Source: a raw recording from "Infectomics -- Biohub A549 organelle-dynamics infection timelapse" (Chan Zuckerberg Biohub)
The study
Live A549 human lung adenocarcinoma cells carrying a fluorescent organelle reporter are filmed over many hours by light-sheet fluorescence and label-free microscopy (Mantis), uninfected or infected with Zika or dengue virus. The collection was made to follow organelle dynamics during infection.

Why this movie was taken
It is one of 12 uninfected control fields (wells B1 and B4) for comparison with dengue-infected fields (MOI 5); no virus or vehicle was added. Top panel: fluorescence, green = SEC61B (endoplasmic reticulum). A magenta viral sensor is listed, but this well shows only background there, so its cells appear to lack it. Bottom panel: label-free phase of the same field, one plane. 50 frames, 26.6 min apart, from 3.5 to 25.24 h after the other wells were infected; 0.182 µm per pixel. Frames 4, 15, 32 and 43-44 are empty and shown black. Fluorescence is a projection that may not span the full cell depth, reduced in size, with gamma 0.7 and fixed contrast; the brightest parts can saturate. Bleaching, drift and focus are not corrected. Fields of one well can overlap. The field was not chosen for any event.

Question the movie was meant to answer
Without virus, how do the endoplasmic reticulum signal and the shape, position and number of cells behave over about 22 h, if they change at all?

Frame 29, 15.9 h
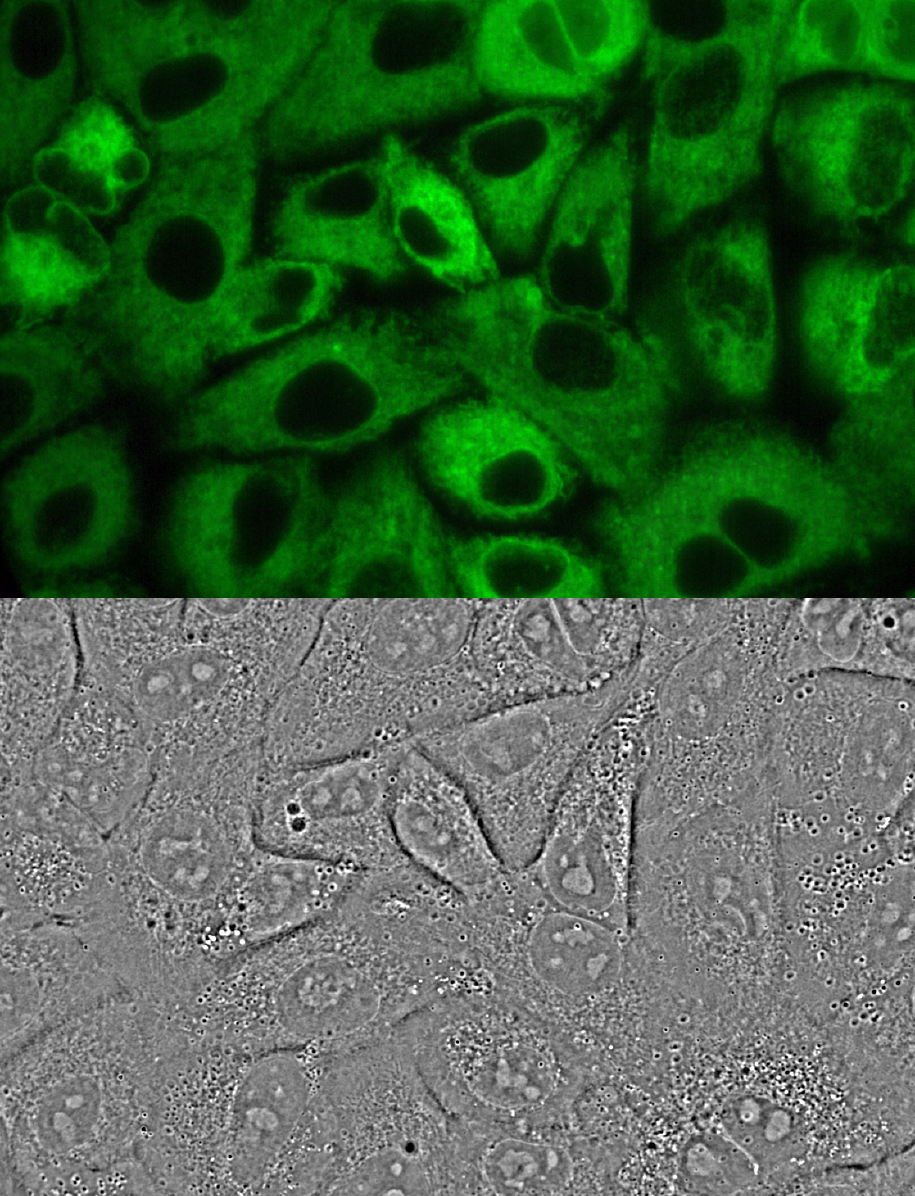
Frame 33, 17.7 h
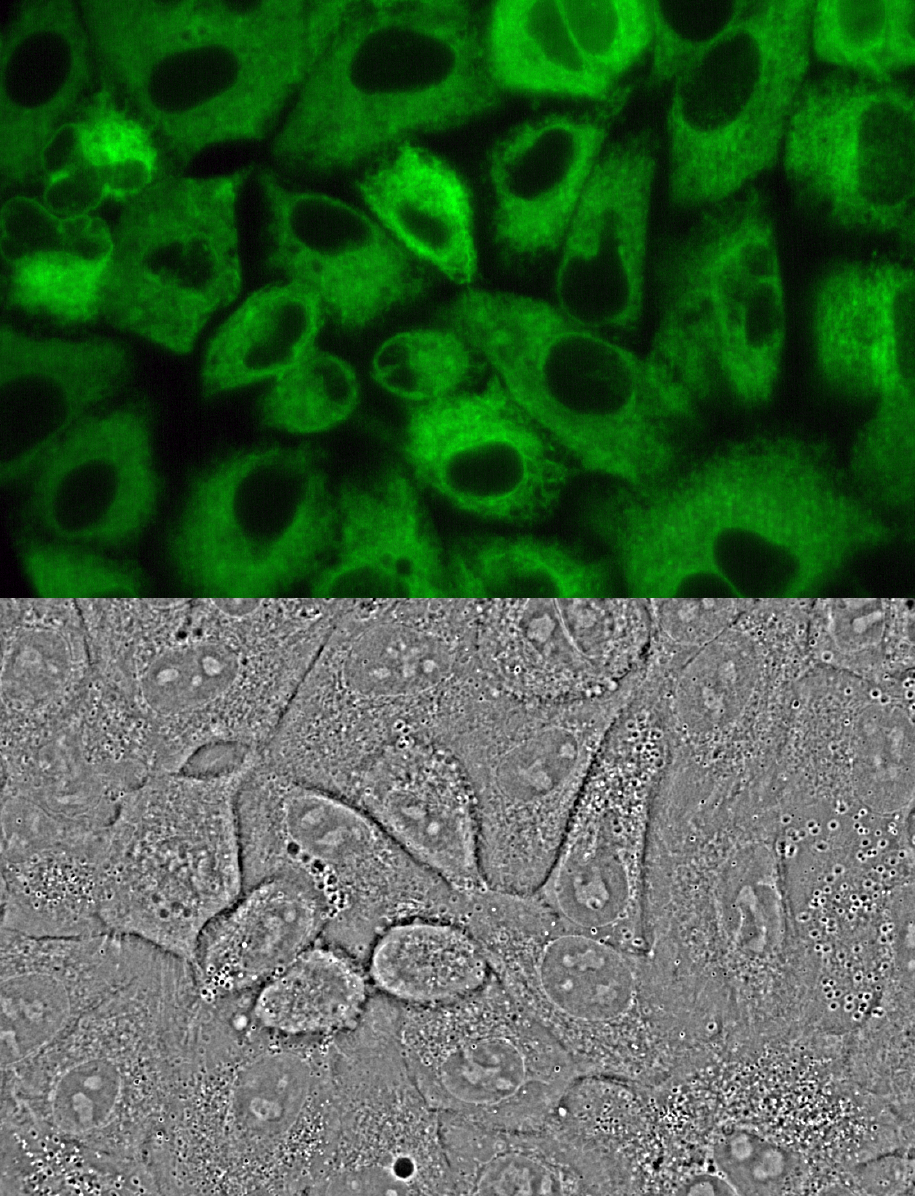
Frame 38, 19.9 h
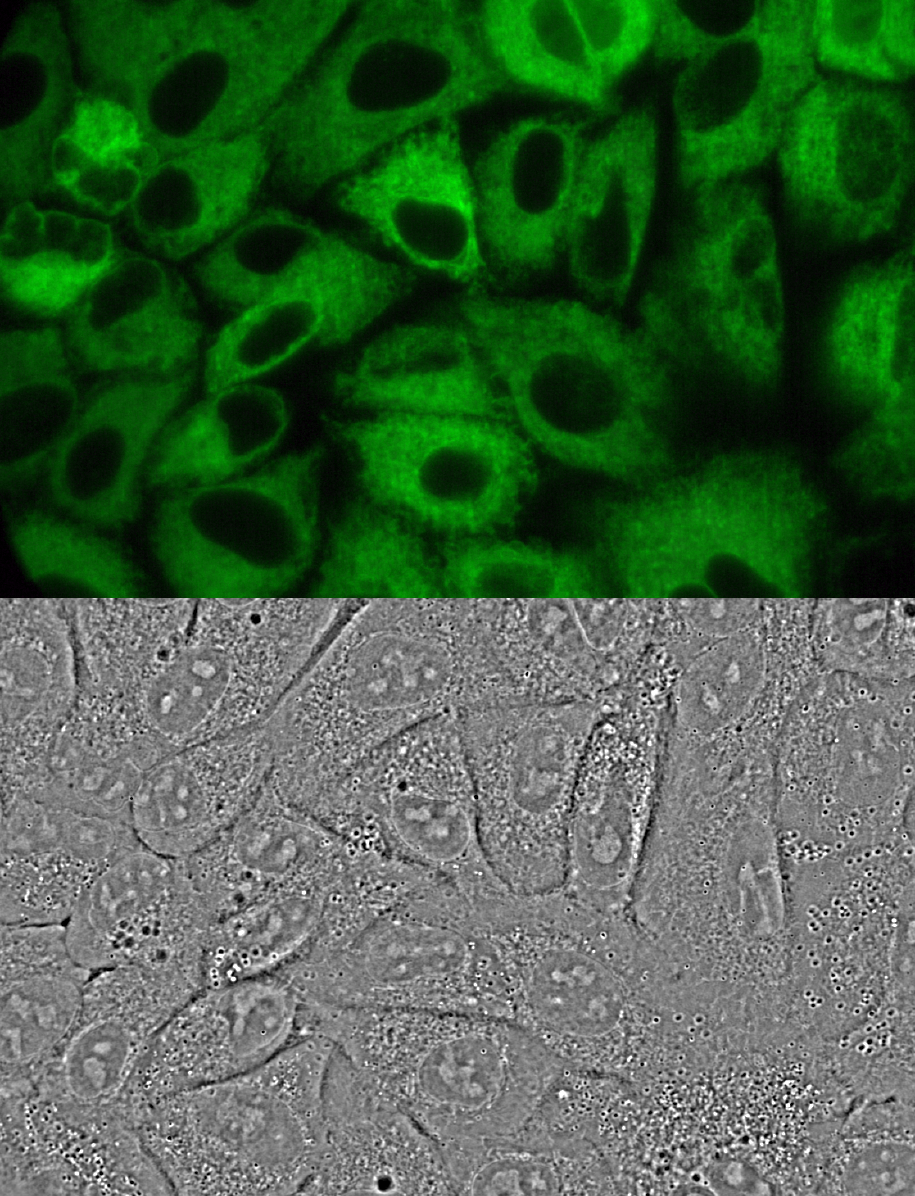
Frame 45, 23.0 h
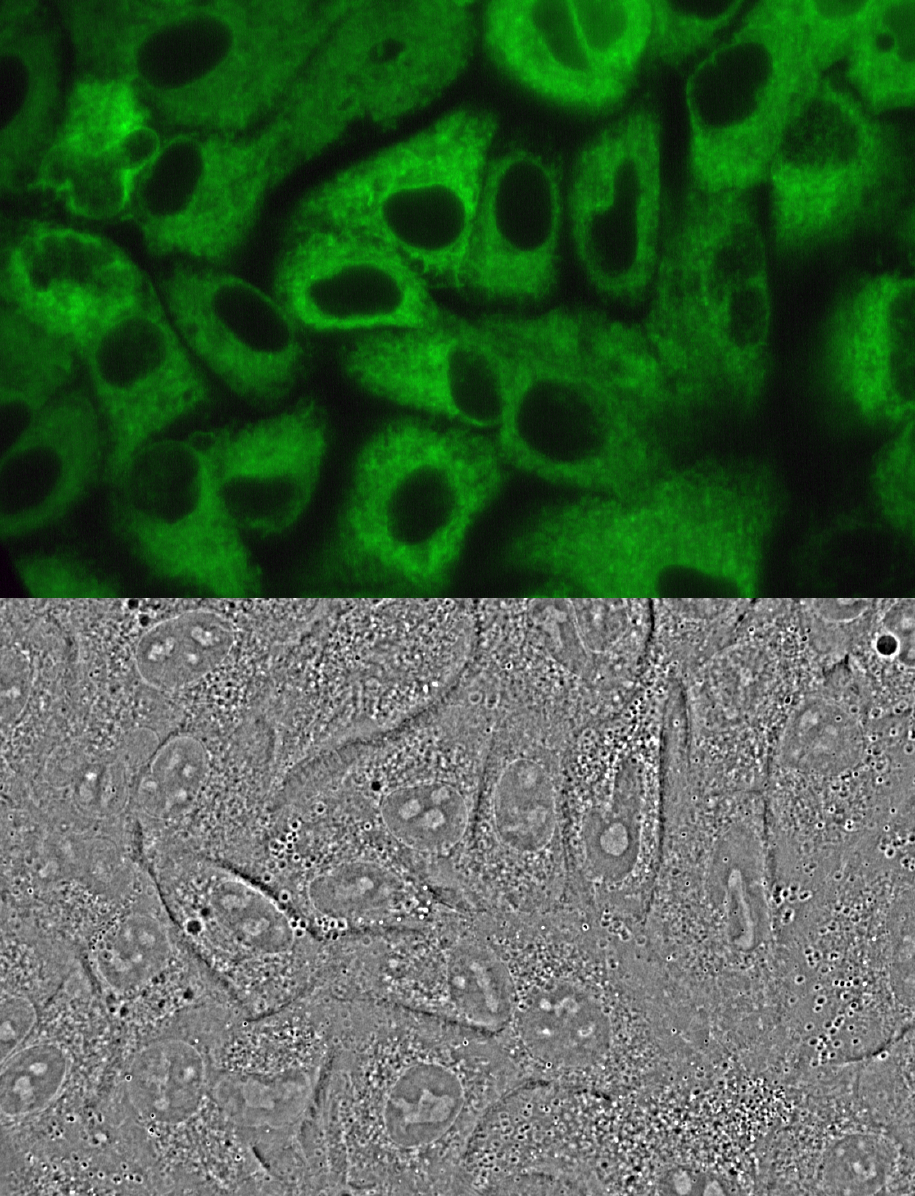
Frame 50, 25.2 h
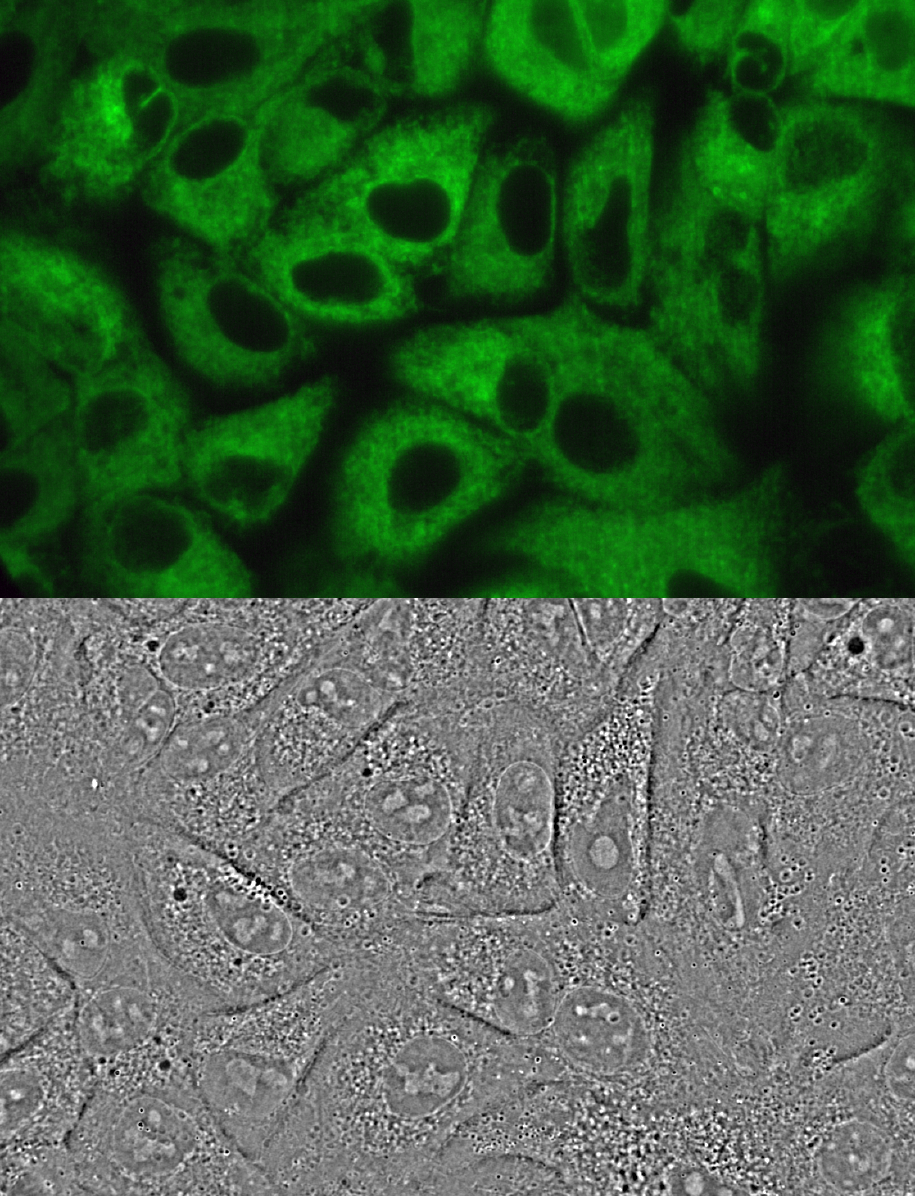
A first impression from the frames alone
Both daughters of one uninfected division build SEC61B-partitioned nuclei, and the upper one keeps them almost ten hours. The mother cell had a large, repeatedly indented nucleus, became smooth only just before mitosis and showed a plate-like bar in phase. From 15.5-15.9 h both daughters carry several round ER-free compartments, each with its own SEC61B rim, and the upper cell gathers a dense SEC61B cap on one side. The upper cell's compartments are still present at 25.2 h, while other daughters mostly become single ovals in one to two hours. Both sisters being affected suggests an error shared through mitosis (missegregation, multipolar chromosome groups) or a faulty inherited lamina, rather than damage in one cell. The cause is inference; no chromosome marker is present.

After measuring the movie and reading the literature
Both daughters of one division have lobed nuclei
In one division of an uninfected lung cancer cell, both daughters had deeply lobed nuclei beside a dense patch of endoplasmic reticulum from the first clear frame after division and kept them for about 8 to 10 hours; the cause was not testable, and milder lobing was seen in other daughters.

When a cell divides, its nuclear envelope is rebuilt from endoplasmic reticulum membrane. Three tests needed to explain this case could not be run: a DNA or lamin marker, a z-stack, and faster sampling. What follows is therefore about shape, not cause.

In one division of an uninfected A549 cell, both daughters (2 of 2) have deeply lobed nuclei. Phase shows one bar at frame 26; curved ER-free masses follow at 27, and folded, SEC61B-rimmed nuclei with nucleoli at 28. Solidity is 0.52-0.71 in the upper daughter over 17 usable frames to 25.2 h, and 0.60-0.81 in the lower over 15 frames to 23.4 h. Two daughters of other divisions, measured the same way, are 0.95-0.97 and 0.89-0.96.

The measurements narrow the first reading in four ways. First, separate nuclei are not shown. Lobes of the upper cell open into each other at frames 39-41 and 45-46, and the lower cell is one component in 12 of 15 frames. But the upper cell is one component in only 6 of 17, one of those despite a visible septum, so one connected nucleus is favoured, not proven. The projection could make lobes look joined or separate; it is unlikely to make the lobed outline, which phase also shows. Second, the lower sister keeps its lobes nearly as long as the upper. Third, the case is the extreme of a range: 6 of 8 hand-chosen daughters were indented for some of their track. The 5.7 h sisters became more indented after starting rounder, and a sister pair in another field of the same well had chambers that largely merged within about 4 h. Fourth, folds in the case also deepen after frame 28, so forces in early interphase probably contribute.

The mother's nucleus was large (215 µm² against a median of 97) and itself lobed for hours before smoothing. However, the daughters are no larger than a smooth control daughter, which does not support polyploidy. By eye, 3 of 4 earlier-indented mothers gave indented daughters and one gave a nearly smooth daughter; this was neither blinded nor complete.

A dense ER cap and granules lie in the concavity, on the side away from the sister. That a centrosome sits there is inference. Extra poles or lagging chromosomes are not visible but cannot be excluded.

The record has no paper and does not mention nuclear shape. The nearest opened paper, PMC13327547, films lobulation arising after mitosis under progerin; YB-1 knockdown and TPX2 excess give related shapes, and blebs can last until the next mitosis. What remains new is one untreated SEC61B lineage. It is a baseline caution: lobed, ER-capped nuclei occur without virus.

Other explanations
(a) Missegregation or scattered chromosomes giving truly separate nuclei or micronuclei (about 20%). For: upper cell in 2-3 components in 11 of 17 usable frames; right lobe looks isolated in 29-31 and 47-48; lower daughter's ER-free mass in two pieces at frame 27. Against: openings in 39-41 and 45-46, lower cell one component in 12 of 15 frames, one bar and no visible extra pole at frame 26. The smooth control's sister also showed two pieces at frame 27, so that sign is not specific.
(b) Mainly interphase squeezing by the ER/centrosome cap or neighbours (about 13%). For: folds deepen after frame 28, and the 5.7 h sisters were rounder at first and indented later. Against: folding already present in both at frame 28.
(c) Vacuoles or droplets (about 2%). A round ER-free body in field_B_1_001000 is a droplet by phase; the case lobes have nuclear outlines and nucleoli, without droplet contrast.
(d) Defective lamina: not separable here from the best explanation.
(e) Projection and focus: overlapping lobes at different depths can look joined, and a shallow slab can make joined lobes look separate, so lobe number and connectivity could be produced by the projection. The lobed outline itself is unlikely to be: it spans about 20 frames, phase shows matching outlines, and neighbours stay smooth.

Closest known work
Nearest: PMC13327547 (passages opened). Progerin-expressing U2OS nuclei become strongly lobulated only after mitosis and envelope reassembly; under 3% misshapen without induction. Same: live lobulation after division. Differs: progerin-induced, not A549.
PMC4350100 (passages opened): YB-1 knockdown in HeLa gives lobulated G1 nuclei without multipolar spindles. Differs: knockdown.
PMC7072206 (passages opened): excess TPX2 in RPE-1 gives doughnut nuclei with centrosomes often inside. Differs: overexpression, doughnuts.
PMC13761373 (passages opened): nuclear blebs form within about 12 h of mitosis and often last to the next one. Differs: blebs, not whole-nucleus lobes.
PMC7289584 and PMC9066052: abstracts only; envelope reformation errors, and ER ensheathing of misaligned chromosomes.
Left as new: only an untreated A549 example followed in SEC61B from lobed mother to both lobed daughters.

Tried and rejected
Compartment counts by mask erosion: unstable (1-5), not used. Upper frames 29 and 42 and several partial masks in a check (5.7 h right daughter frame 22; field_B_1_001000 right daughter frame 36 and left daughter frame 40): not used as shape evidence. Frame 33 as a single component: withdrawn. Polyploidy as part of the explanation: downgraded. Dataset-wide base rate: not run, because gaps between cells segment as nuclei. 'Micronucleus' of the field_B_1_001000 mother: a droplet. Ten searches found no report in untreated A549, which is weak evidence of absence.

